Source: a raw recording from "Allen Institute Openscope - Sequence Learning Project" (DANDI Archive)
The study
Head-fixed mice on a running wheel passively watch three 2 s greyscale natural movie clips (A, B, C) while two-photon imaging records several visual cortical areas before, during and after training on a fixed A-B-C sequence. It asks whether cortical neurons come to predict a learned sequence, and whether this is common to several areas.

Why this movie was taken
It is one of many recordings in the collection, not chosen for what it shows. It comes from a training session with no earlier one on record: repeats 75-85 of 500, 7 min in. The mouse (683238, male, 100 days old, Cux2-CreERT2;Camk2a-tTA;Ai93) is awake; its recorded running speed is 0 throughout. The field is anteromedial visual cortex (AM), 275 µm deep. GCaMP6f in upper-layer excitatory neurons brightens when a cell fires. Left: fluorescence. Right: the same field as dF/F over each pixel's median in this clip, 0% (black) to +89% (white); flickering speckle is noise. Clips run back to back: A starts at 0.8 s and every 6 s after, B 2 s and C 4 s after each A. There are 142 frames over 59.32 s, about 0.42 s apart, each averaging 4 raw frames, so faster changes are blurred. Motion-corrected, smoothed; pixels 1.21 µm.

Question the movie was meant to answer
Which cells, if any, change in brightness, when, and is there any relation to clips A, B and C or their repeats?

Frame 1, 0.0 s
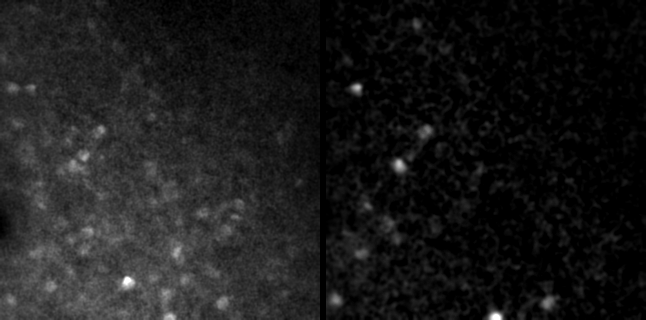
The field is a sheet of upper-layer excitatory neurons in AM, a higher visual area that receives input from primary visual cortex and other cortical and thalamic sources. When a neuron fires, calcium enters its soma and binds GCaMP6f. The signal rises quickly but takes several hundred milliseconds to decay, so each frame reflects firing over roughly the last second, not single spikes. Such populations usually fire sparsely, with each cell preferring particular image features. The test is whether the same cells fire at the same moment of A, B or C on each 6 s repeat. Locking to a clip would show sensory drive; it would not by itself show prediction.

The mouse is still, and clip C is about 1.2 s in. Only a few somata are clearly above their own medians: one at the lower edge, one near the left edge and one in the central-left cluster, with weaker neighbours. The neuron with the brightest raw fluorescence shows no dF/F increase, so its brightness is near its usual level, perhaps from high expression or sustained calcium. The dark patch at the left edge is probably a blood vessel. These cells could be responding to C or firing spontaneously; only repeats can separate those.

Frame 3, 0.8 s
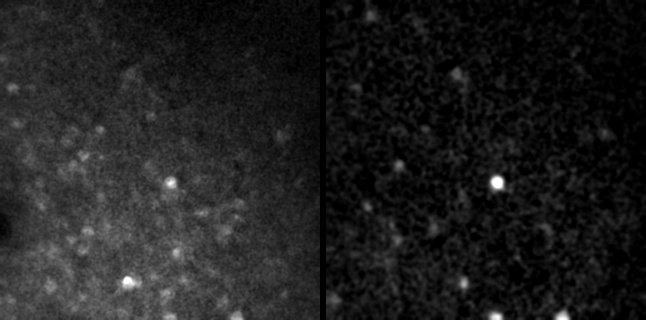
The active set turns over within a second as C gives way to A. A neuron near the middle of the field, at baseline at 0.4 s, reaches the top of the dF/F scale by 0.8 s, which probably reflects a short burst rather than a single spike. A second soma at the lower edge rises with it, and a small source appears beside, not on, the brightest raw neuron.

Meanwhile the left-edge neuron has mostly faded by 0.4 s, as expected if its firing stopped and calcium was cleared. In the central-left cluster, the upper neuron peaks at 0.4 s and then falls, so these neighbours do not fire as one unit. The first lower-edge neuron stays bright throughout, so it probably kept firing.

The central neuron's rise falls at the C-to-A switch. With each frame averaging about 0.4 s, it could be a response to late C, to A's onset, or spontaneous; the next switch, at 6.8 s, is the first test.

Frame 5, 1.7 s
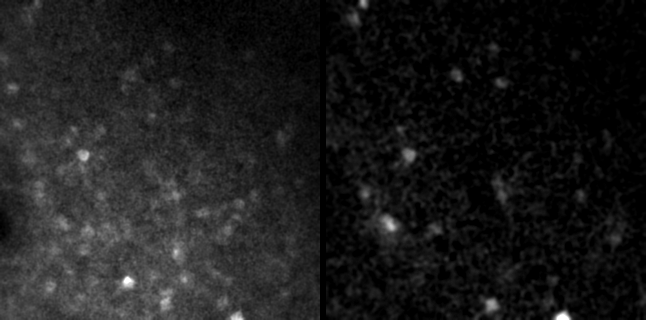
Activity passes quickly from one small group of neurons to another during the first second of A, as expected if each cell fires briefly at a different moment, whether driven by successive images or spontaneously. Two neurons in the upper field peak together at 1.3 s, one from near baseline and one already faintly active, and both have dimmed by 1.7 s. By then a central-left cluster neuron is bright, next to the one that was weakly active at 0.8 s, along with cells at the upper-left and lower edges.

The central neuron falls at 1.3 s and is near baseline by 1.7 s, fitting calcium clearance after a short burst. It therefore does not fire through A, although a brief onset response or late-C response remains possible. One lower-edge neuron fades early, while the other stays bright, probably through continued firing.

At the lower left, a diffuse rise at 1.3 s sharpens into a soma-sized source, perhaps a neuron together with nearby neuropil. One pass cannot establish locking to A.

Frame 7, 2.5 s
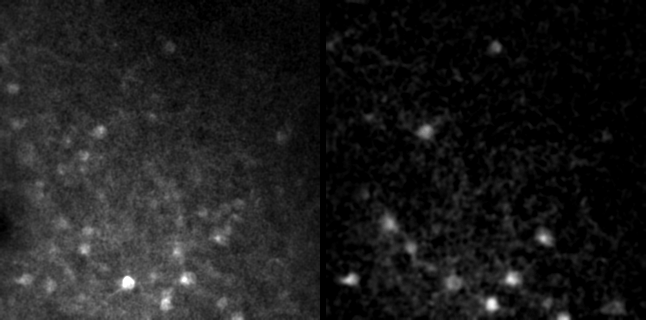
More neurons become active late in A, and they are mostly different from those active at 1.7 s. By 2.5 s several lower-field somata have risen, along with the upper neuron of the central-left cluster, which also fired late in C, and one near the top. All precede B's onset at 2.8 s, so B's images cannot have caused them; late-A images, spontaneous firing or a shared change in arousal remain possible.

Their timing is staggered. A left-sided neuron below the cluster and a right-of-centre cell peak at 2.1 s, 1.3 s into A, and are nearly back to baseline by 2.5 s, while a lower-right neuron begins rising at 2.1 s and strengthens. One lower-edge cell drops at 2.1 s and brightens again, suggesting two separate bursts. Its neighbour at the edge fades, whereas the lower-left source persists, probably with continued firing.

The brightest raw neuron now rises modestly above its median: its high baseline had not meant it was unresponsive. The repeat at about 8.5 s will test whether this late-A group returns.

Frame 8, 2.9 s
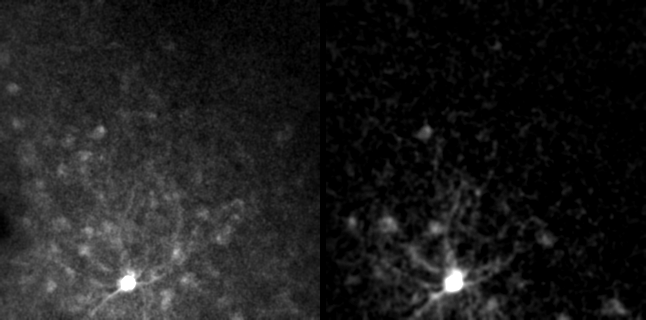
One neuron now fires far harder than its neighbours: the brightest raw neuron, only modestly raised at 2.5 s, saturates the dF/F scale, and its dendrites light up with it, reaching well over 100 µm from the soma. This probably reflects a strong high-frequency burst. In other cortical pyramidal neurons, spikes travel back into the dendrites and open voltage-gated calcium channels; local dendritic spikes could add to this, but at 0.4 s per frame their order cannot be resolved.

The cell's rise began before B's onset at 2.8 s, so B cannot have started it, though the first images of B might have contributed to the peak. Late A or spontaneous bursting fit as well.

Meanwhile most of the late-A group dims together, several cells almost to baseline, so their firing probably stopped. A soma above the bursting neuron and one near the left edge brighten slightly. The burst therefore did not come with a general rise in activity, which argues against a population-wide arousal surge.

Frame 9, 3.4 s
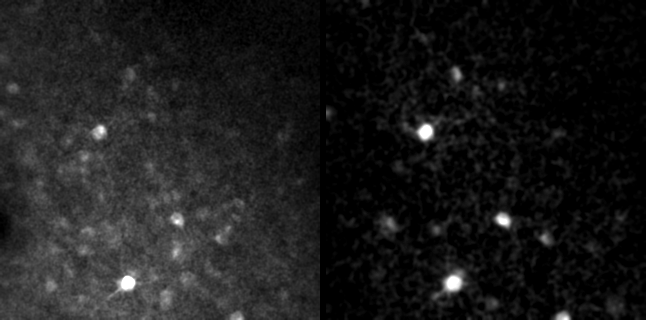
The bursting neuron's dendrites empty of calcium well before its soma. Within 0.4 s the long branches fade almost to baseline, leaving only short stretches by the cell body, which still saturates the dF/F scale. Thin branches have more membrane per volume, so pumps clear them faster, and weaker dendritic signals also drop out of the noise sooner. The strongest firing has therefore probably ended, though saturation hides whether the soma has begun to fall or is still spiking.

About 0.6 s into B, a different small group is active. The upper cluster neuron, well above the bursting cell, now saturates; it was already active at 2.5 s and had dimmed by 2.9 s, so it has fired at least twice and only the second, stronger episode follows B's onset. Another neuron between it and the bursting cell, to the right, goes from baseline to near the top of the scale. An upper-field cell and a lower-edge cell also rise. B's images could drive these rises, but spontaneous firing is equally possible. Their return near 9.4 s would favour B.

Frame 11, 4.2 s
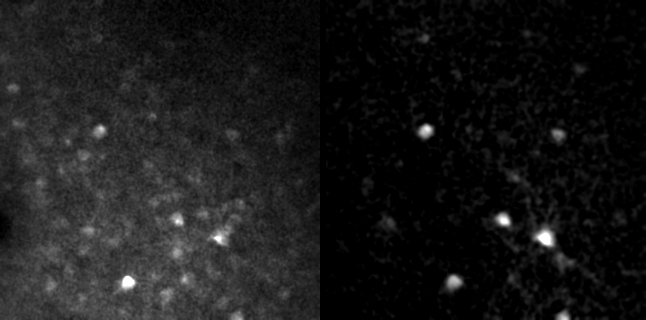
A second neuron now bursts strongly enough to fill its dendrites with calcium. This cell, in the lower right, was faintly active at 3.4 s and nearly quiet at 3.8 s, then saturates by 4.2 s, with thin branches extending many tens of micrometres from its soma. As in the earlier burst, backpropagating spikes probably load the branches, possibly helped by local dendritic spikes. It comes about 1.4 s into B, so a response to B's onset alone is unlikely; a later B image or spontaneous bursting fits better. The test is about 10.2 s.

The first bursting neuron's soma has left saturation by 3.8 s and stays well above its median, as expected if firing slowed or stopped and calcium is clearing slowly. The neuron well above it remains saturated at 3.8 s, then declines. The cell beside the new burster stays bright throughout, probably with continued firing, while a neuron in the upper right rises gradually. These separate time courses argue against one shared drive.

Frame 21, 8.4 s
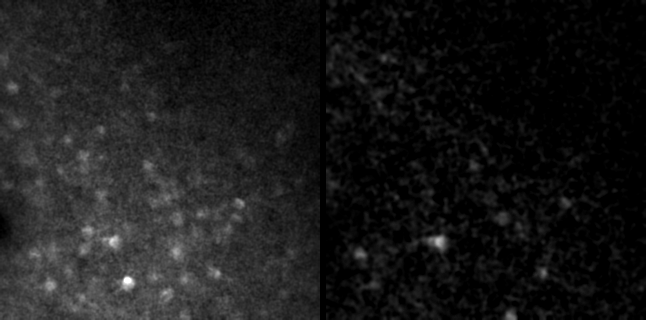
One neuron fires again at the moment of A at which it fired before, while the rest of the first-pass sequence fails to return. The right-of-centre cell that peaked 1.3 s into the first A brightens by about 40% at 8.0 s, 1.2 s into the second, and is back near baseline a frame later. It is the only clearly active soma at that moment. Drive by A's later images is therefore a candidate, although two events could be chance.

Most of the population falls silent through C. By 5.0 s the second bursting neuron has lost its dendritic signal while its soma is still bright, the same order of clearance as the first, and the neuron beside it is close to baseline. C, starting at 4.8 s, evokes only weak rises, in a lower-left cell at 5.9 s and near the central-left cluster and lower edge at 6.3 s. At 7.2 and 7.6 s almost no soma exceeds its median, and the central neuron is at baseline, which weakens a reliable response to A's onset.

At 8.4 s a few lower-field neurons become active, the strongest with a short process. Late A also recruited lower-field cells on the first pass, but a match is unproven. The fainter upper-left haze could be neuropil or slight tissue movement.

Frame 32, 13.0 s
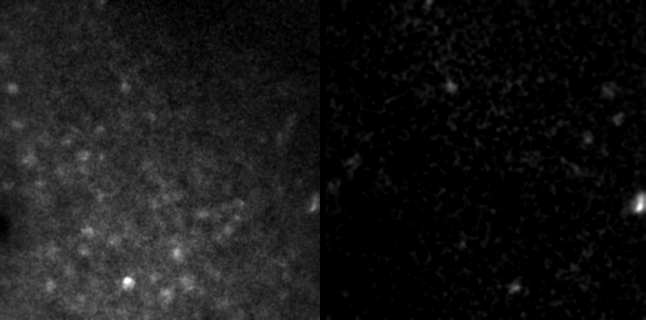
A third neuron fires strongly enough to load its process with calcium, and its main burst follows B's onset. This lower-left cell was active late in A at 8.4 s, fell back to about 20% by 8.8 s, then climbed to saturation by 9.3-9.7 s with a longer process. It therefore fired in two episodes: B, starting at 8.8 s, did not cause the first but could have driven the second. The process is mostly clear by 10.1 s while the soma stays bright, then the soma fades into C, the clearance order seen before. About 0.5 s into B, a left-edge neuron is also near saturation, then mostly fades by 10.9 s.

The earlier bursts do not return at their tested times. The first bursting neuron stays near its median, and no dendrite-filling burst reappears in the lower right at 10.1 s. Two cells from the first B do return weakly, the upper cluster neuron at 9.3 s and the upper-right neuron at 9.7 s, so B could still influence them with variable strength.

Late in C, small groups rise briefly. A right-edge neuron is weakly active at 12.2 s and reaches its peak at 13.0 s; since A starts at 12.8 s, its rise probably reflects late C or spontaneous firing, with A perhaps adding.

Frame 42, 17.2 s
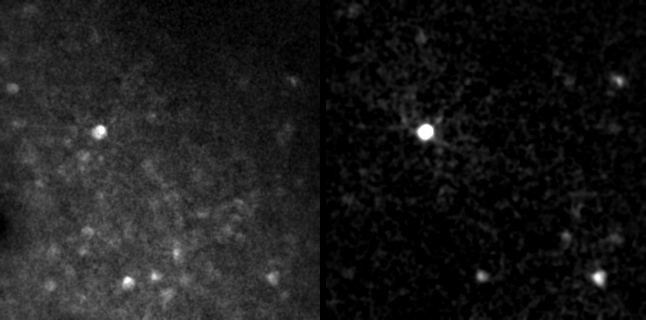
The upper neuron of the central-left cluster, which saturated 0.6 s into the first B, now bursts more strongly at a different moment, while most of its neighbours stay quiet. It is weakly active at 16.4 s, then saturates at 17.2 s with faint short processes around its soma, probably dendrites loaded by backpropagating spikes. C began at 16.8 s, so it cannot have started the rise but may have boosted it; late B or spontaneous bursting fits equally.

The right-of-centre neuron, by contrast, keeps its place in A. It is active at 13.9 and 14.3 s, 1.1 to 1.5 s into the clip, and gone by 14.7 s, for the third A running, so drive by A's images is becoming likely. An upper-field neuron that fired 0.5 s into the first A is active at 16.0 s, 1.2 s into B.

The right-edge neuron fades soon after A begins, so A did not sustain it. The lower-field group seen late in the first two As is largely absent at 14.3 s, and no dendrite-filling burst appears in the lower right at 16.0 or 16.4 s. By 17.2 s a lower-right, an upper-right and a lower-field neuron are also bright; the lower-field cell was already rising in B, whereas the lower-right one rises from near baseline after C's onset.

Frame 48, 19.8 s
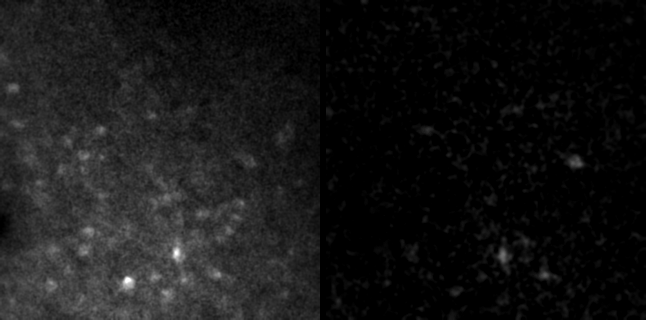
The bursting cluster neuron clears its calcium, and the population is almost silent when A begins at 18.8 s. Its processes are nearly back to baseline by 17.7 s and clear by 18.1 s, while its soma stays saturated until 18.1 s, then falls steadily to near its median by 19.8 s. This smooth decline suggests firing had ended or become sparse by about 18.5 s, though saturation hides the exact moment.

During C, a cluster neuron below it rises, peaks at 18.1 s and is gone by 18.9 s. The same neuron was active at 0.4 s, 1.7 s into an earlier C, so late-C images are a candidate drive. The other cells active at 17.2 s fade at different rates.

The central neuron again stays quiet at A's onset, further weakening a reliable onset response. About 1 s into A, the right-of-centre neuron rises by about 25%, along with two lower-field cells. This is the fourth A in succession in which it has fired 1.0 to 1.5 s after the clip began, and it has been quiet in between. Such timing favours drive by A's later images over chance, with a response that varies in size.

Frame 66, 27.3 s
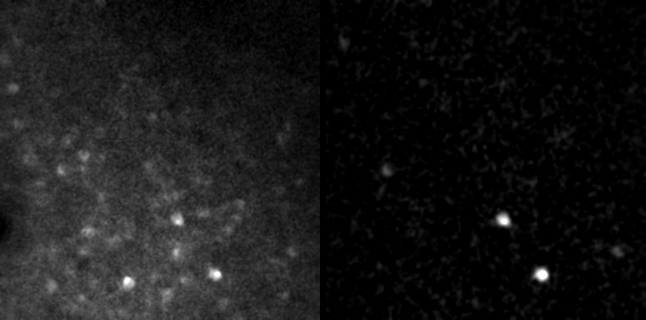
A lower-field neuron fires hard at the end of A in two successive repeats, and its neighbour joins after B begins. The lower cell is weakly active about 1 s into A both times, then saturates at 20.6 and 26.5 s, just before B; at 26.5 s its dendrites also fill, so this was a strong burst. B cannot have started it. Late-A images or anticipation of B fit equally, but it also fires strongly at 23.1 s, early in C, so late A is not its only moment. The upper cell rises modestly at 21.0 s and strongly at 26.9-27.3 s, each time after B's onset. It also saturated early in the first B, so B's first images could drive it on some repeats; 33 s is the next test.

Two other cells favour B. An upper-field neuron fires 0.7 s into B at 21.5 s, after firing 1.2 s into the previous B, and a source at the upper-left edge brightens at 22.3 s, 1.5 s into B, as it did more weakly at that phase of the previous two Bs.

The right-of-centre neuron, still active at 20.2 s, stays silent through the next A, so A does not drive it every time. A lower-right neuron bursts at 23.6 s, probably filling its dendrites, which are clear by 24.8 s while its soma stays faintly active. It was faint late in B, so C probably boosted rather than started it.

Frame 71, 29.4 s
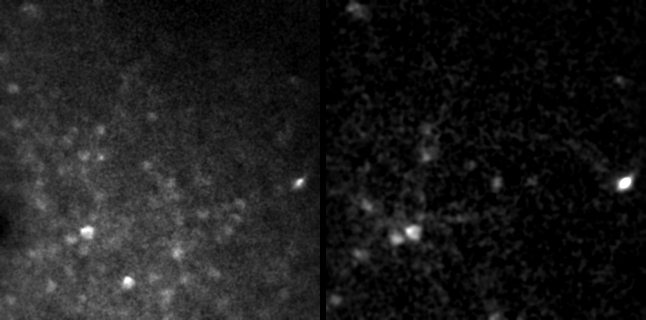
Activity passes from the lower-field pair to a different group early in C. The pair's upper neuron drops from saturation to a faint trace by 27.8 s, while the lower stays bright to 28.2 s and fades out by 29.4 s. The lower cell probably kept firing longer or had more calcium to clear, so the two share a rise but not a full time course.

Late B again recruits two cells seen at this phase before. The upper-field neuron is active at 27.8 and 28.2 s, about 1.0 to 1.4 s into B, then falls to baseline within a frame; this is its third B in succession. The upper-left-edge source peaks at 28.2 s, 1.4 s into B, its fourth in succession, though weak signal lasts into C. B's images are now a likely drive for both.

At 29.4 s, 0.6 s into C, a right-edge neuron goes from near baseline to saturation, with a faint process that is probably a dendrite. A lower-left neuron brightens abruptly too, but its immediate neighbour was already rising at 28.6 s, before C's onset at 28.8 s. C's images could therefore drive the first two, but cannot have started the third. The right-edge cell is not the one active around 13 s, which lies about 30 µm away. The test is 35.4 s.

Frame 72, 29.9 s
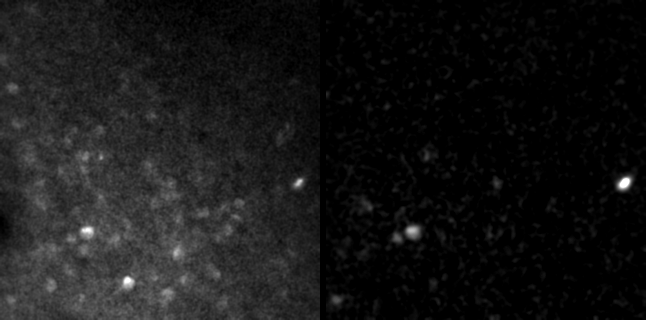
Early C recruits no further neurons by 29.9 s, 1.1 s into the clip, and most of the group active at 29.4 s is already clearing its calcium. The upper-left neuron drops to baseline within one frame, and the weaker left-sided and central-left cells fade to traces. This suggests that their firing was brief and small, so even GCaMP6f's decay takes them quickly into the noise.

The right-edge neuron is the exception. Its soma still saturates the dF/F scale while its faint process is no longer distinct, the same order of clearance as in the earlier bursts. Its strongest firing has probably passed, although saturation could hide continued spiking.

In the lower-left pair, the neuron that brightened abruptly dims only slightly, while the neighbour that began before C loses more of its signal. Their staggered decline fits separate firing episodes better than one shared input. C's later images, so far, sustain no broad response.

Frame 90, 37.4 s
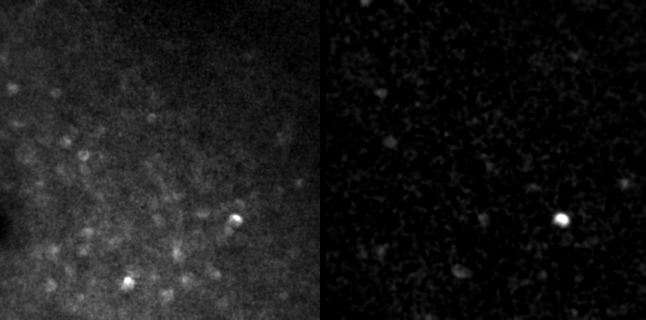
The right-edge neuron passes its test: at baseline at 34.9 s, it saturates by 35.3 s, 0.5 s into C, against 0.6 s in the previous C, and is faint by 37.4 s. Matching delays make early-C images its best candidate drive, although four earlier Cs passed without it.

The right-of-centre neuron also fires again in A, rising by 60% at 32.0 s, 1.2 s into the clip. It has now done so in five of six As and at no other clip moment. A third candidate returns at 36.2 s, 1.4 s into C: the cluster neuron that fired late in C at 0.4 and 18.1 s.

Other cells follow no such schedule. The lower-field pair does not return together around 33 s, when a single cell beside the brightest raw neuron is active. A central-left neuron saturates by 32.0 s, dims, rises again at 34.1 s and clears by 34.9 s. Another cell in that cluster has separate episodes at 31.6, 34.1-34.5 and 35.3 s, so it fires in A, B and C alike.

A right-sided neuron, already rising at 36.2 s, saturates at 37.4 s; A, starting at 36.8 s, may have added to its firing but cannot have started it.

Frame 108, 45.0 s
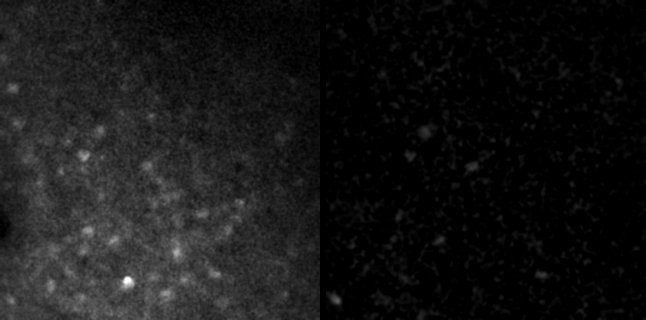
Firing passes between two neurons on the right, about 15 µm apart, again without spreading through the population. The upper cell, already active before A, dips at 37.9 s and saturates again by 38.3 s. By 40.0 s, 1.2 s into B, it is down to a faint ring, while the cell just below it saturates and fills long dendrites, probably through a high-frequency burst. Those branches mostly clear within 0.4 s, while the soma stays bright to 41.2 s and is faint by 42.5 s. The burst comes at nearly the same phase of B as the lower-right event at 4.2 s, but in a different neuron next to it, so this is not a repeat.

The right-of-centre neuron stays near baseline in one A, at 38.3 s, then rises by 60% at 44.2 s, 1.4 s into the next. It has now fired in six of eight As, always about 1.0 to 1.5 s in.

A left-sided neuron saturates 0.4 s into C and is faint by 42.5 s. The right-edge cell stays quiet at 41.2 and 42.5 s, so C does not drive it reliably. A central-left cluster neuron, weakly active at 40.0-41.2 s and back at baseline by 42.1 s, rises as A begins and saturates 1 s in, so A could drive this episode. At 45.0 s, just into B, activity is sparse and weak: the lower-field pair shows no strong return.

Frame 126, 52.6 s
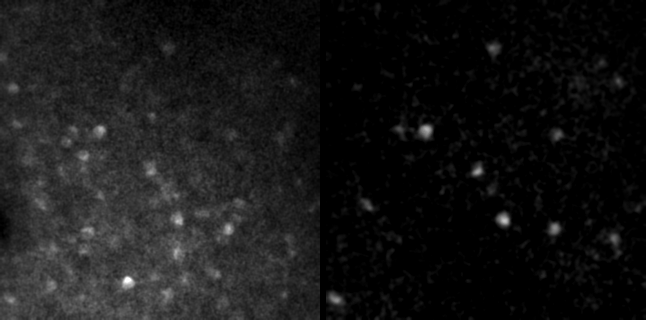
The lower cell of the right-sided pair, which burst 1.2 s into the previous B, fires in B again. It rises at 45.4 s, peaks at 45.9 s, 1.1 s into B, is nearly quiet by 47.5 s, and is active again at 52.2-52.6 s, 1.4 to 1.8 s into the next B. Three successive Bs fit drive by similar images, and C is unlikely because it begins only at 52.8 s. However, six earlier Bs passed without it, so a slow change in its excitability may also be involved; 58.5 s is the next test. The upper-left-edge source again peaks late in B, at 46.3 s.

The lower-field pair fires out of step. Its lower cell is active at A's onset, saturates at 49.6 s and remains bright to 51.3 s. This outlasts the decay of a single burst, so it probably kept firing across A's changing images. Its upper cell saturates at 52.2 s, again in B but later in the clip than before.

The upper-field neuron that fired in earlier Bs is active 0.4 s into A at 49.2 s, close to its first-pass time in A, so images in both clips may drive it. The right-of-centre A neuron stays silent. Another upper-field neuron, active by 50.1 s, spans the A-to-B switch.

A central-left cluster neuron saturates at 45.9-47.1 s, fades through C and is almost at baseline by 48.8 s. At 52.6 s it stays quiet while a neighbour above it fires.

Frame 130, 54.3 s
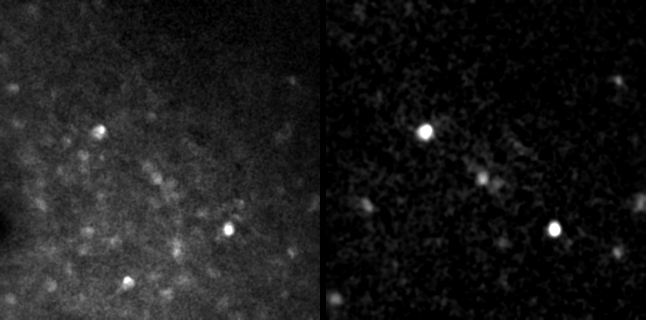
The right-sided neuron that fired in the two previous Bs now gives a much stronger burst at the B-to-C switch, saturating its soma and loading branches in several directions by 53.0 s. It was already moderately active from 52.2 s, so C, starting at 52.8 s, cannot have started its firing, though C's first images may have added to it. Most of its dendritic calcium is gone within a frame, while the soma stays saturated to 54.3 s, the clearance order seen before.

The upper cluster neuron has two separate episodes: moderately active late in B, almost at baseline by 53.4 s, then saturated 1.5 s into C. It has now fired strongly early in B, early in C and late in C, so no single clip moment explains it.

A right-edge neuron brightens by 53.0 s and fades through C. It is the cell that was active around 13 s, not the one that fired 0.5 to 0.6 s into two earlier Cs. Its two episodes fall at different phases, late in C and just after C's onset, which argues against locking.

Near the middle, one neuron goes quiet before a close neighbour rises, again without population-wide recruitment.

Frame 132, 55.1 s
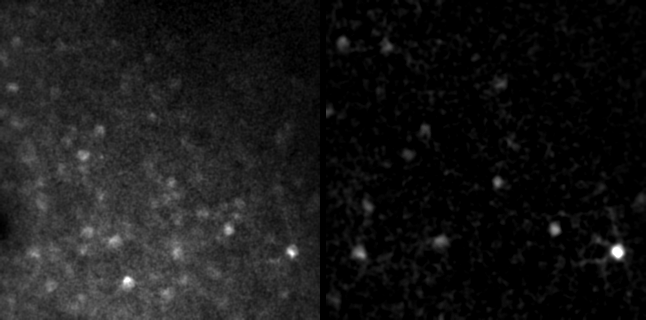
A lower-right neuron bursts at the C-to-A switch, saturating its soma and loading branches on several sides by 55.1 s, 0.3 s into A. It was already modestly active at 54.3 and 54.7 s, so A, starting at 54.8 s, did not begin its activity, though A's first images may have triggered the strong burst. It is not the lower-right neuron that burst in B at 4.2 s, nor the one that burst early in C at 23.6 s, so several cells in this region can burst hard, each on its own occasion.

The saturated cluster neuron loses most of its signal by 54.7 s and is a faint ring by 55.1 s, consistent with residual calcium signal in cytoplasm around a GCaMP-poor nucleus. The right-sided burster clears more slowly, probably after heavier or longer firing.

The lower-left neuron that burst early in B at 9.3 s reappears at 54.7 s, now late in C, and loses about half its signal within a frame. Near the middle, one cell fades while its neighbour persists. Weak rises at the lower left, upper left and upper middle follow A's onset, but one pass cannot establish drive.

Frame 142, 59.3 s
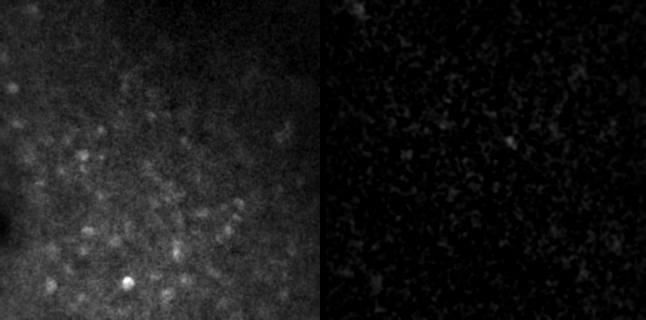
Late A brings a short burst of strong firing in three central-left and lower-left neurons, then the population falls almost silent. One cluster cell saturates by 56.0 s and the cell below it by 56.4 s, when the lower-left neuron, already active, peaks with a short process. All three precede B at 56.8 s. The first is faint by 57.2 s, then rises again 1.3 s into B, so it fires at two clip phases within one repeat. The lower-right burster loses most of its dendritic signal by 56.0 s but keeps a bright soma to 57.2 s.

The right-of-centre neuron responds weakly, about 20%, at 56.0-56.4 s, and the upper-left-edge source returns at 58.1 s, 1.3 s into B. The right-sided neuron of the three previous Bs stays at baseline at 58.5 s, weakening late B as its drive. At 59.3 s, 0.5 s into C, almost nothing fires.

Across these repeats most strong bursts follow no clip, but a small subset does. The right-of-centre neuron rose above 20% in seven of ten As, always 1.0 to 1.6 s in and never elsewhere, and the upper-left source did so late in six of ten Bs. These responses are modest and skip some repeats, as expected if images set when a cell may fire and its variable excitability sets whether it does. They show stimulus-related timing; prediction is untested here.

